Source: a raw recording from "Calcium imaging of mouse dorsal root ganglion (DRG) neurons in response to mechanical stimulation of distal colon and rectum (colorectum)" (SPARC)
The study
The authors recorded dorsal root ganglia (DRG) still connected to the mouse colorectum, to characterise how colorectal sensory neurons respond to mechanical and chemical stimuli and where they lie in the ganglia.

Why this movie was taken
It is one of many recordings, not chosen for what it shows. It films the L6 ganglion of mouse 20200910 (saline group), live ex vivo, widefield; the file name says layer 3. VGLUT2 sensory neurons express GCaMP6f (brighter when calcium rises). The stimulus, read from the file name, is graded colorectal distension (steps from 15 to 60 mmHg); onset times are not recorded. Only a small share of a ganglion's neurons serve the colon. Left: fluorescence, reduced in size. Right: the same field, aligned, showing each spot's rise over baseline relative to its surroundings (black none, white 6%), lightly smoothed. It hides field-wide changes; focus shifts, movement or debris can light it up, and rings or crescents are probably dust. 175 frames, one in 7 of 1225, so brief events can be missed. No time stamps or scale; complete recordings of this series last about 30 to 35 s.

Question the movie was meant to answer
Do any neurons in this ganglion change calcium during colorectal distension and, if so, which, when and for how long?

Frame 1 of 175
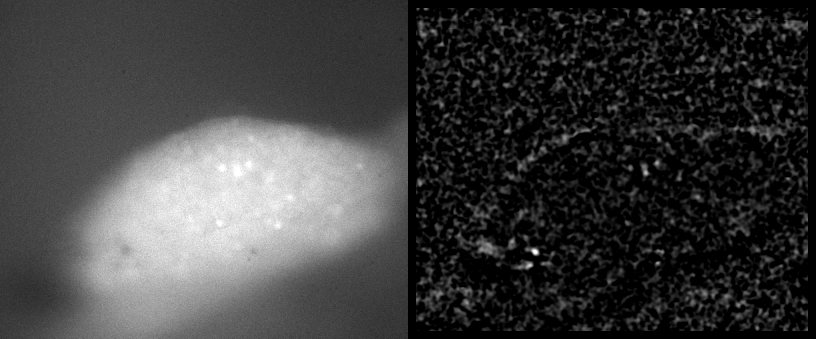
The L6 dorsal root ganglion houses the cell bodies of sensory neurons, each with one axon branch reaching peripheral tissue and another entering the spinal cord. A small minority serve the colorectum. When distension stretches the gut wall, mechanically gated channels in those endings depolarise them, and spikes travel up the axon. Spikes that invade the soma open voltage-gated calcium channels, and GCaMP6f brightens; the signal then decays over roughly a second or more as calcium is cleared. Graded pressure should separate low-threshold afferents from high-threshold ones, many of them probably nociceptors.

For now the ganglion looks largely at rest. Most of its VGLUT2 neurons merge into a diffuse glow, since widefield also collects light from out-of-focus cells, while a few compact somata stand out, notably a cluster near the upper margin. Their brightness may reflect high resting calcium, strong expression or good focus, so it does not by itself mean firing. That cluster shows only a faint rise over baseline, too weak to call activity from one frame. The strongest rise, toward the lower end, borders a dark speck, and the ganglion's edge is faintly lit too, so slight movement past debris explains these better than a neuron responding.

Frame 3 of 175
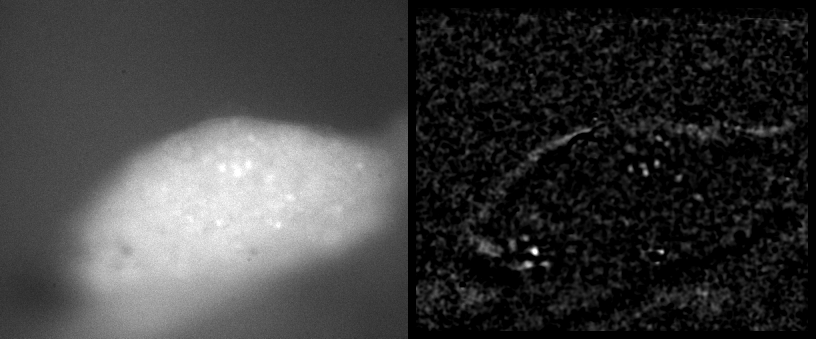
No neuron starts a clear calcium response here. Several somata near the upper margin, including the bright cluster, stay slightly above baseline at fixed positions, with similar strength throughout. They stand out better mainly because the background grain has faded. The earlier note called the cluster's rise too weak to judge; its persistence now makes random noise unlikely.

The cause remains open. The interval probably lasts about 0.4 s, shorter than typical GCaMP6f decay in a soma, so these cells could still be clearing calcium from earlier firing or could be firing tonically. But they are elevated together from the outset with no visible onset, and the ganglion's margin is lit too, which fits a small focus or position difference from baseline; early bleaching could add to it. The lower spots, including one now clearer beside a second dark speck, still look like displaced debris. Nothing yet ties any cell to distension.

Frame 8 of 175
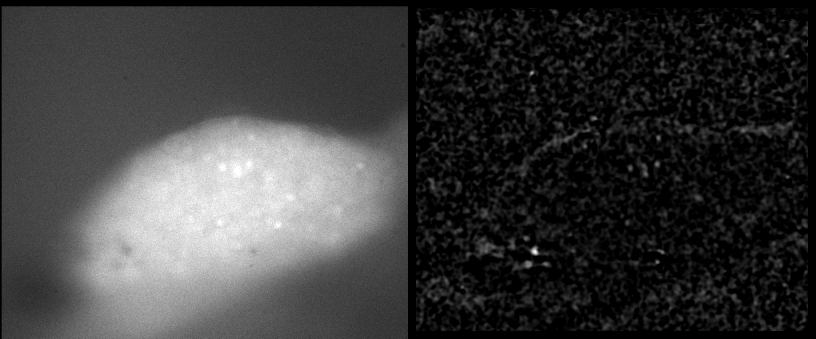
No neuron begins a calcium response over this interval, roughly 1 s. Instead, the small elevation in the upper cluster weakens, and a few fainter somata nearby sink towards the background. The ganglion's margin, which has no somatic calcium signal of its own, fades over the same period, most clearly in the last two frames. A shared decline in cells and tissue edge favours a change in the ganglion's position or focus, perhaps with early bleaching, over calcium being cleared after firing. Clearance in the cluster could still contribute, since its pace would suit GCaMP6f decay.

The first distension probably begins at the end, because the ganglion starts to leave its resting position, opening a blank strip along the image border after alignment. Two other recordings of this ganglion start to shift on the same sampled frame, which handling or gut contractions would hardly reproduce. A computer-controlled pressure step, the method published for this kind of preparation with 15 mmHg as the lowest pressure (PMC6513768), would pull on the ganglion through its nerve in this way. No soma answers within these first tenths of a second. The persistent spots beside the dark specks remain best explained by debris.

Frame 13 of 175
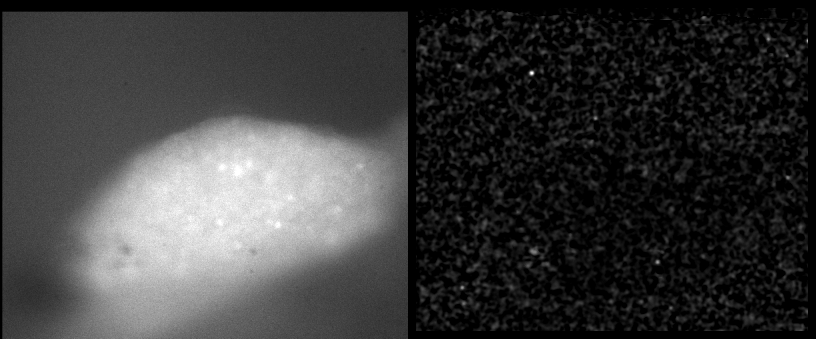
The L6 neurons still show no calcium response to what is probably the first distension. The upper cluster's small elevation shrinks towards the background within the first few tenths of a second, while the ganglion margin and the spots beside the dark specks fade too. Because debris and tissue edge cannot clear calcium, this shared time course strengthens the earlier reading that position or focus produced these signals, and weakens the idea of somata recovering from firing. The cluster stays bright in raw fluorescence, so its brightness alone does not indicate firing.

The ganglion moves a little further and then holds, as it would while the colon is kept at a steady pressure: the blank border widens early and stays nearly constant. Pinpoints that sharpen meanwhile, the strongest outside the tissue, are probably dust displaced by alignment. Within about 1 s of the shift no afferent has visibly fired. A faint, soma-sized patch beside the cluster at the end is too weak to call a response.

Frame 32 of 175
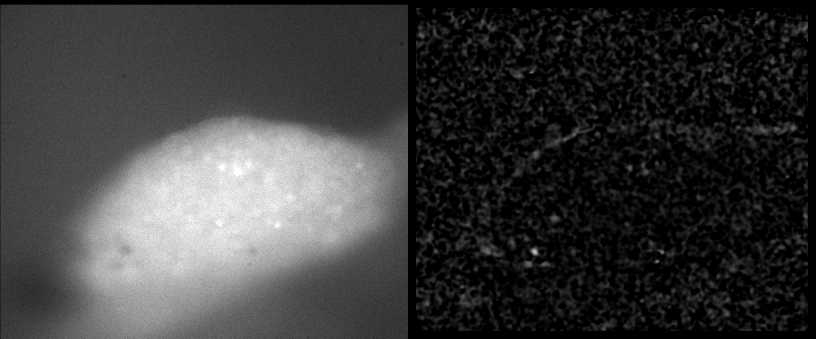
One L6 neuron, deep in the half of the ganglion nearer the dark specks, fires twice while the ganglion is held displaced, probably by the first pressure step. Its soma is silent at first, rises by 3 to 4% within about 0.4 s, roughly 2.3 s after the displacement began, and fades over about 1 s. It rises again just under 2 s after the first rise, to a similar height. Both rises begin while the blank border is steady and no neighbour changes, so movement does not explain them. In this kind of preparation a single action potential usually raises somatic GCaMP6f by more than 3%, recovering in 1 to 2 s (PMC6513768), so one or a few spikes each time would be enough. The other somata stay quiet, and the faint patch beside the upper cluster does not develop.

In the last sampled step the ganglion swings most of the way back toward its resting position: the blank border narrows, the sharp pinpoint outside the tissue fades, and the margin, a few somata of the cluster and the tissue beside the dark specks rise slightly together, much as in the opening frames. That is probably the release of pressure, and the shared rise is positional rather than firing. The neuron's second rise comes just before it. Two brief rises cannot show whether stretch of the colon drives the cell.

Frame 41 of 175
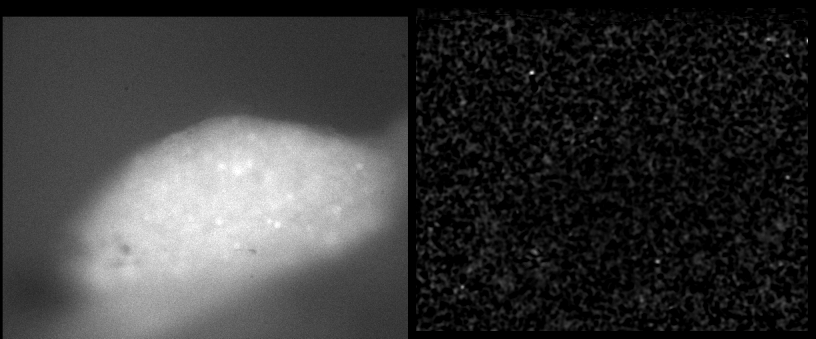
The neuron that fired just before the ganglion swung back now clears its calcium, fading toward background over about 1.5 s, while no other L6 neuron responds. The small elevation in the upper cluster lasts about 1.5 s too, but then vanishes together with the signals at the ganglion's margin and beside the dark specks. The cluster does not outlast the margin, as a calcium rise would be expected to do, and the shared signals drop within about 0.4 s, fast for complete somatic GCaMP6f clearance. Position or focus therefore explains the cluster better than firing.

A second pressure step has probably just begun. The ganglion jumps away again, and about a third farther than in its first displacement: the blank border widens abruptly and the pinpoint outside the tissue returns. A few compact somata near the lower side become distinct as the dark specks sharpen, but they do not rise over baseline, so they have probably come into focus rather than activated. The larger shift fits a higher pressure in a graded series, and the same jump on the same sampled frames in two other recordings of this ganglion argues against handling or contractions.

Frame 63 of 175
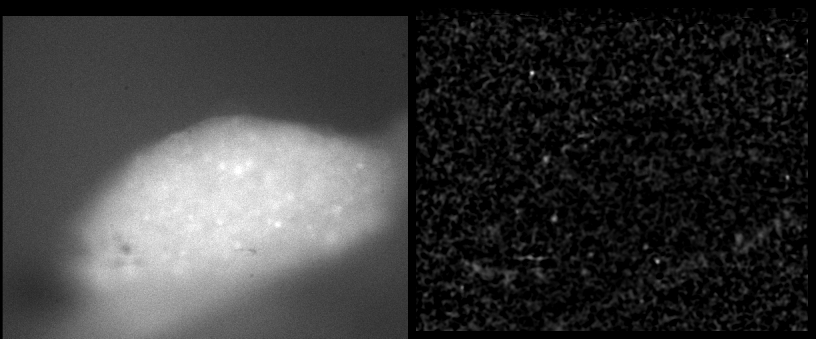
The neuron deep in the half nearer the dark specks fires again, twice, while the ganglion is held in its second displacement. Its soma brightens within about 0.4 s, starting about 0.3 s after the jump, fades over roughly 2 s without quite reaching background, then brightens again to a similar level about 2.5 s after the first rise and is falling by the end. These are the clearest rises so far, each about 4%. The streak beside the specks and the lower margin also appear early, but they stay lit while this soma rises and falls twice, and the blank border is constant throughout. Movement therefore cannot easily explain it.

One or a few spikes each time, opening somatic calcium channels and followed by clearance, would produce this pattern. The first rise comes close to the presumed onset of the step but the second does not, and in the previous displacement the cell waited more than 2 s, so it has no fixed delay. The cell may be a colorectal afferent driven sparsely by distension, but ongoing spontaneous firing would look the same so far. A weaker spot nearer the upper margin persists without clear transients, so it remains uncertain. The bright cluster stays silent.

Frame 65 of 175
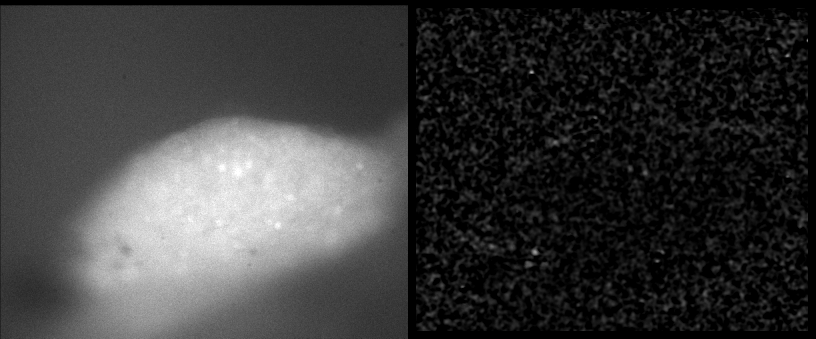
The neuron deep in the half nearer the dark specks finishes clearing the calcium from its last firing as the ganglion swings back, probably on release of the second pressure step. Its soma has been fading for over a second, is still slightly raised in the frame before the shift and falls close to background in the last frame, about 0.2 s later. Most of the decline came while the ganglion was steady, as GCaMP6f clearance would give; the final drop may be hastened by a change of focus. The weaker spot nearer the upper margin is lost or displaced at the same moment, the blank border narrows sharply, and several compact somata on the lower side blur along with the thin dark fragment.

No neuron fires at the release itself. The new paired spots lie beside the dark specks and appear with the shift, so displaced debris explains them better than newly recruited afferents.

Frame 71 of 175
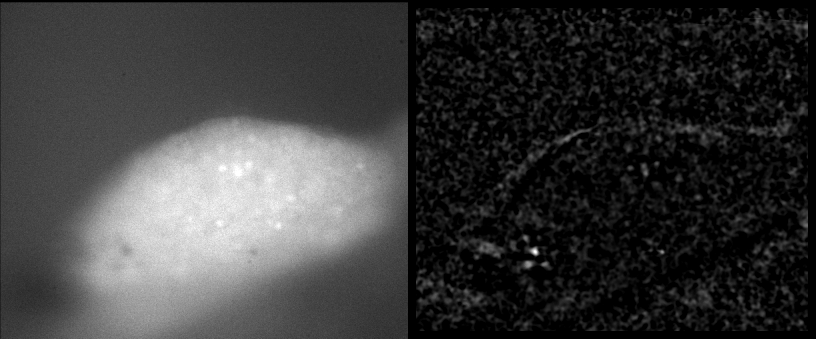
No L6 neuron fires convincingly here; the ganglion rests near its opening position between what are probably two pressure steps. A soma between the upper cluster and the ganglion's margin becomes distinct by a few percent just after the shift, but it then holds roughly steady instead of decaying, and the same soma is raised in the opening frames and in the earlier return. Its rise therefore belongs to this position or focus rather than to spikes.

The cluster's own return is probably not firing either: its somata step up within a few sampled frames, together with the margin and the tissue beside the dark specks, then plateau without decaying. The blank border stays narrow, so the ganglion has apparently settled near its resting position. The neuron that fired twice in the last displacement stays silent, but this pause is too short to tell whether it needs distension to fire.

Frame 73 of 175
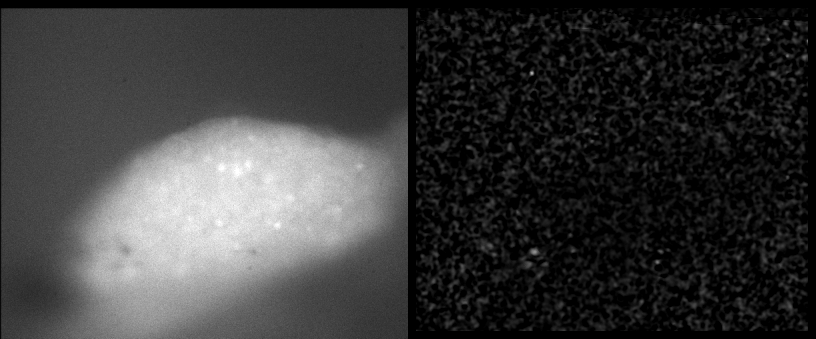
No L6 neuron starts a calcium response here; instead the ganglion starts to move away again, probably as a third pressure step begins, about 6 s after the second. The upper cluster holds its small elevation for one more sampled frame, then loses most of it in a single step of about 0.2 s. The margin signal vanishes with it and the spots beside the dark specks weaken sharply, while the blank border widens and the pinpoint outside the tissue returns. Calcium clearance in a soma would be slower and would not take the tissue edge with it, so this supports the earlier reading that the cluster's plateau was positional, not firing.

The neuron active in the earlier displacements shows no clear rise, but the ganglion is caught partway through its shift, so one frame says little. The two other recordings of this ganglion also shift on this frame, as a timed pressure source would make them do; gut contractions or handling would not keep such time.

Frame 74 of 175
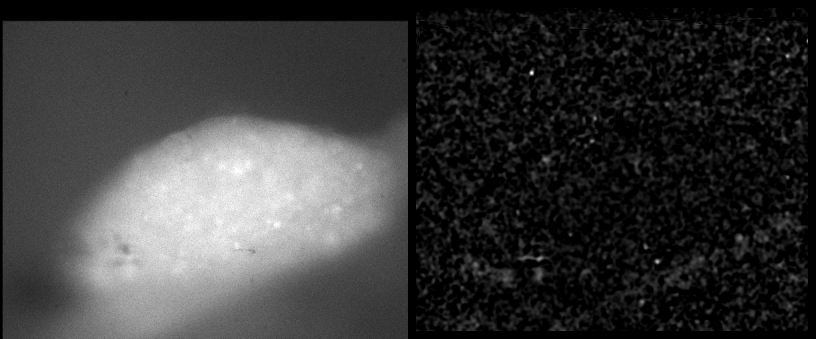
No L6 neuron begins a convincing calcium response here; the ganglion is completing its jump, probably under the third pressure step. The blank border widens further within about 0.2 s, beyond its width in the second displacement, which fits a still higher pressure. The dark specks and the thin fragment sharpen while the upper cluster and a compact soma on the lower side blur. Focus has probably moved toward the plane of the debris and away from those cells, so their dimming does not report calcium clearance.

The streak beside the specks and a diffuse glow along the lower margin return together, as in the second displacement, when the deep neuron fired twice. That cell shows no clear rise now. Displacement alone therefore does not light it, which supports spike-driven calcium as the source of its earlier signal. A faint spot near the upper margin is too weak to call firing.

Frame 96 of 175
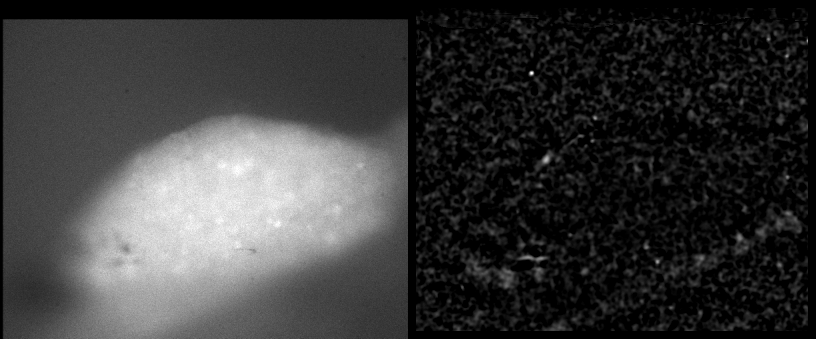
The neuron deep in the half nearer the dark specks fires once during the third displacement. It is silent for roughly 2 s after the jump, rises by about 3% within about 0.4 s, and fades over the next 1.5 s or so, while the blank border and the signals along the ganglion's edge stay nearly constant. One or a few spikes followed by calcium clearance would fit. This is the same delay as its first rise in the first displacement, but in the second it began almost at once, so timing is still no proof that distension drives it.

One soma-sized spot stays lit at the ganglion's upper margin, on the side toward the dark specks. It strengthens early, fluctuates and is brightest at the end, without the quick rise and slower decay of a spike. The thin streak that joins it could resemble an axon, but it follows the tissue edge and the opposite margin stays lit too. Displacement of the ganglion explains both better than a firing neuron, though a cell at the edge with modestly raised calcium remains possible. The upper cluster stays silent, so what is probably the third pressure step recruits no obvious group of afferents.

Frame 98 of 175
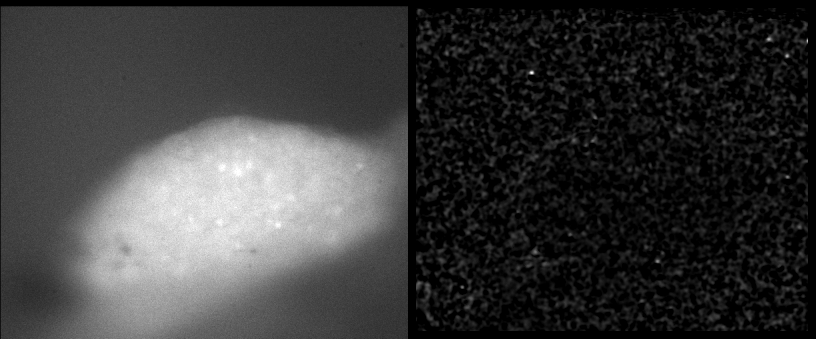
No L6 neuron starts a calcium response here; the ganglion swings back again, probably as the third pressure step is released, and the soma-sized spot at its upper margin disappears with the shift. That spot weakens first, over about 0.2 s, as the opposite margin also fades and the blank border begins to narrow. It is almost gone one sampled step later, when the border narrows sharply and the streak beside the dark specks vanishes. Calcium clearance would not take the tissue edge and debris signals with it, so this supports the earlier reading of displacement rather than a neuron with raised calcium. The deep neuron has already faded to background.

Focus has probably moved back toward the upper cluster, whose somata sharpen in raw fluorescence as the specks and thin fragment blur. The cluster still shows no clear rise over baseline, and the pinpoint outside the tissue remains, so the ganglion has covered most but not all of the way to its resting position. No afferent visibly responds to the release.

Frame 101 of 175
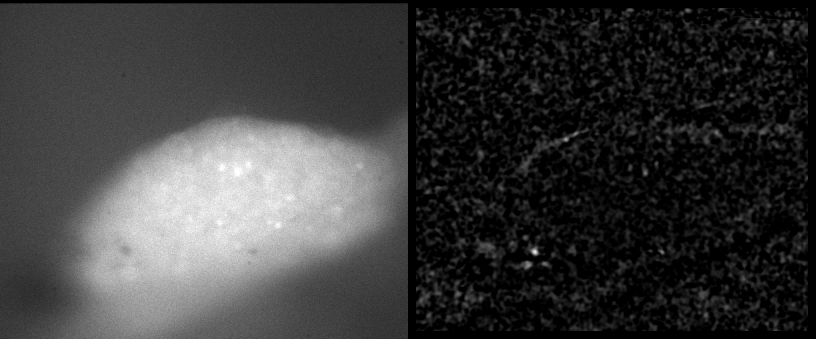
No L6 neuron starts a convincing calcium response here; over about half a second the ganglion completes its return toward the resting position it held at the opening. The spots on and beside the dark specks light up within one sampled step and strengthen a little more, while the upper margin emerges as a thin line along the tissue edge. The blank border narrows and the pinpoint outside the tissue disappears.

The upper cluster regains only a faint elevation, along with the margin, as in the opening frames and the two earlier returns. Spike-driven calcium need not recur at the same position each time, so this repetition again favours displacement over firing. The brightest spot coincides with a dark speck, which has probably shifted or blurred relative to baseline, so it is not a newly recruited afferent. A quick start followed by a slower final approach is what tissue would show as it recoils after the colon is released, and no afferent responds to that release.

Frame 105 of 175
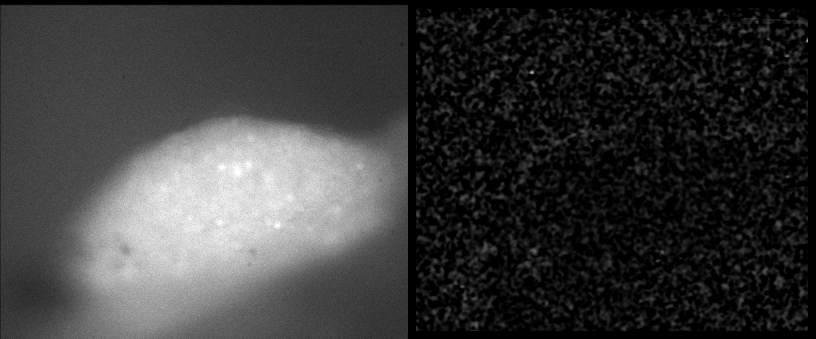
No L6 neuron starts a calcium response here; the ganglion holds near its resting position for roughly 0.6 s, then starts to move away. The signals at the margin and beside the dark specks stay fairly steady, then nearly vanish together in the last sampled step, about 0.2 s. The blank border widens slightly and the pinpoint outside the tissue returns. The upper cluster stays bright in raw fluorescence while losing its faint elevation, so this is again displacement, not calcium clearance.

The three returns began about 6 s apart, lasted only about 1.5 s, and were separated by displaced periods of 4 to 5 s. That matches the published protocol for this kind of preparation, 5 s steps of 15, 30, 45 and 60 mmHg from computer-controlled valves (PMC6513768). The displacement has grown with each step, and two other recordings of this ganglion follow the same timing frame for frame, so the movements very probably mark the distensions, although no pressure trace confirms it. A fourth step, expected to be 60 mmHg, has then just begun, and high-threshold afferents would be most likely to fire in the coming seconds.

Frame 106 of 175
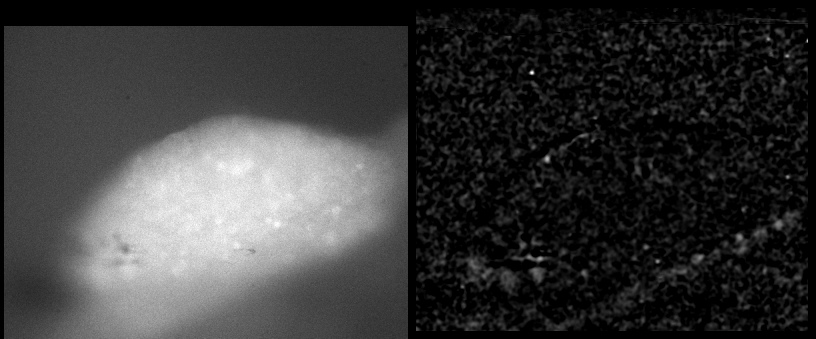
No L6 neuron starts a convincing calcium response; the ganglion completes its jump under what is very probably the fourth and strongest pressure step. The blank border widens sharply within one sampled step, about 0.2 s, to roughly a quarter more than in the third displacement. The upper cluster blurs into a patch and the dark specks and thin fragment sharpen, so focus has again moved away from those cells.

The soma-sized spot at the upper margin returns in the same step, joined to its streak along the tissue edge, as do the line beside the specks and the glow along the lower margin. Spikes can raise somatic calcium this fast, but they would not light debris and tissue edge too. The spot's return with this position strengthens the view that displacement produces it.

The deep neuron that fired in each earlier displacement shows no clear rise at this onset, nor did it at the first or third. If the step is 60 mmHg, no high-threshold afferent in focus answers it within this first fraction of a second.

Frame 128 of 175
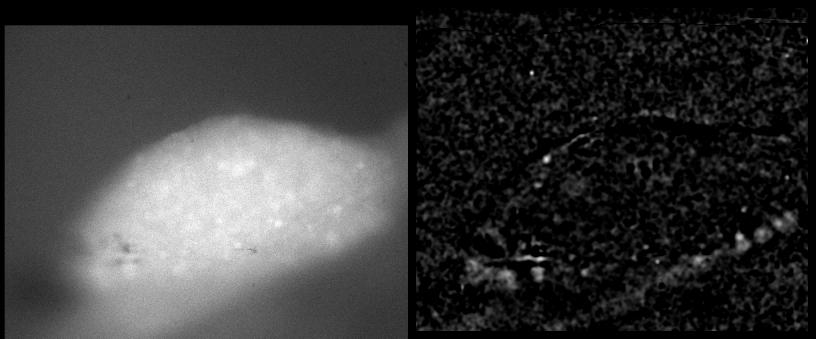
The neuron deep in the half nearer the dark specks fires again, about 2.2 s into the fourth displacement. Its soma is absent at first, rises by about 3% within about 0.4 s, fades over the next 1.5 s or so and stays faintly raised afterwards. The streak beside the specks, the upper-margin spot and the blank border hold steady meanwhile, so this is calcium entry and clearance rather than displacement. It lies where the earlier rises were, so it is very probably the same cell, again firing one or a few spikes.

Elsewhere, the margin spot and the row of patches along the lower edge strengthen early and then persist together, as displaced tissue would. A broad, dim patch deeper in persists too, without a transient. The ganglion stays displaced for roughly 4 s, as before. If this is the 60 mmHg step, it recruits only one visible afferent in this focal plane, and that cell gives a single small rise, no larger than those at the presumed lower pressures. Its firing does not grow with pressure.

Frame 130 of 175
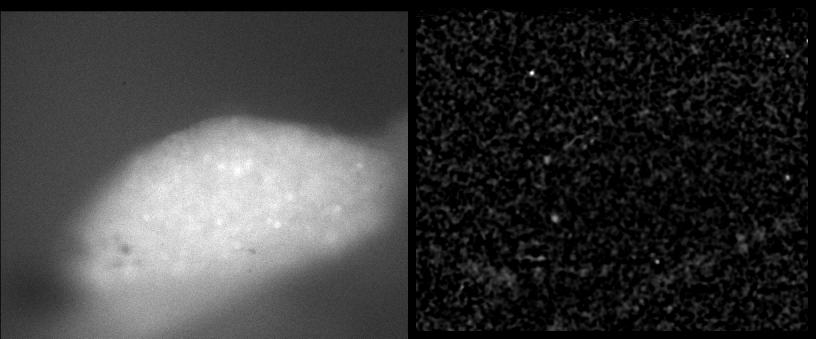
The neuron deep in the half nearer the dark specks starts another calcium rise at the very end of the fourth displacement. Its soma is barely above its previous level at first, rises by the next sampled frame while the ganglion is still displaced, then strengthens further as the tissue moves, reaching about 3% over some 0.4 s in all. One or a few spikes opening somatic calcium channels would fit. In raw fluorescence, the matching soma also becomes distinct.

The ganglion begins returning in the last step: the blank border narrows, the specks and thin fragment blur, and the margin spot, streak and lower-edge patches fade. The upper cluster sharpens without rising over baseline, so refocusing alone poorly explains the one soma that does rise, although it may enhance its final brightness.

The cell fires just before the presumed release, as it also did at the end of the first displacement, but not at the ends of the second and third. This rise comes about 2.3 s after the one before it, close to the spacing of its earlier paired rises, so a slow, irregular ongoing discharge remains as likely as a response to pressure.

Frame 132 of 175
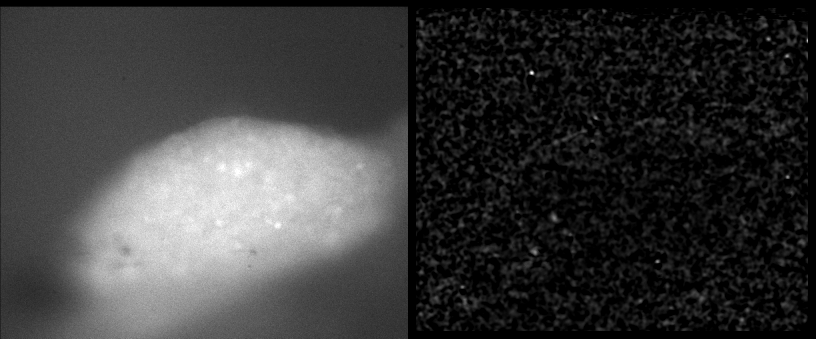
The deep L6 neuron in the half nearer the dark specks appears to be clearing calcium after it fired, while the ganglion keeps moving back toward its resting position. Its soma stays about as bright for one more sampled step, then dims but remains above background, over roughly 0.4 s in all. The upper-margin spot and the streak beside the specks fade faster, so this cell outlasts the displacement signals. That strengthens the case for real calcium entry, although changing focus may hasten its dimming, as its soma also becomes less distinct in raw fluorescence.

The spot that appears last lies on the larger dark speck, as in earlier returns, so it is debris rather than a second afferent. The upper cluster stays silent. This return comes about 6 s after the last one began, keeping the regular rhythm, and very probably marks release of the fourth pressure step. The cell's rise began just before that release, so the release itself did not cause it.

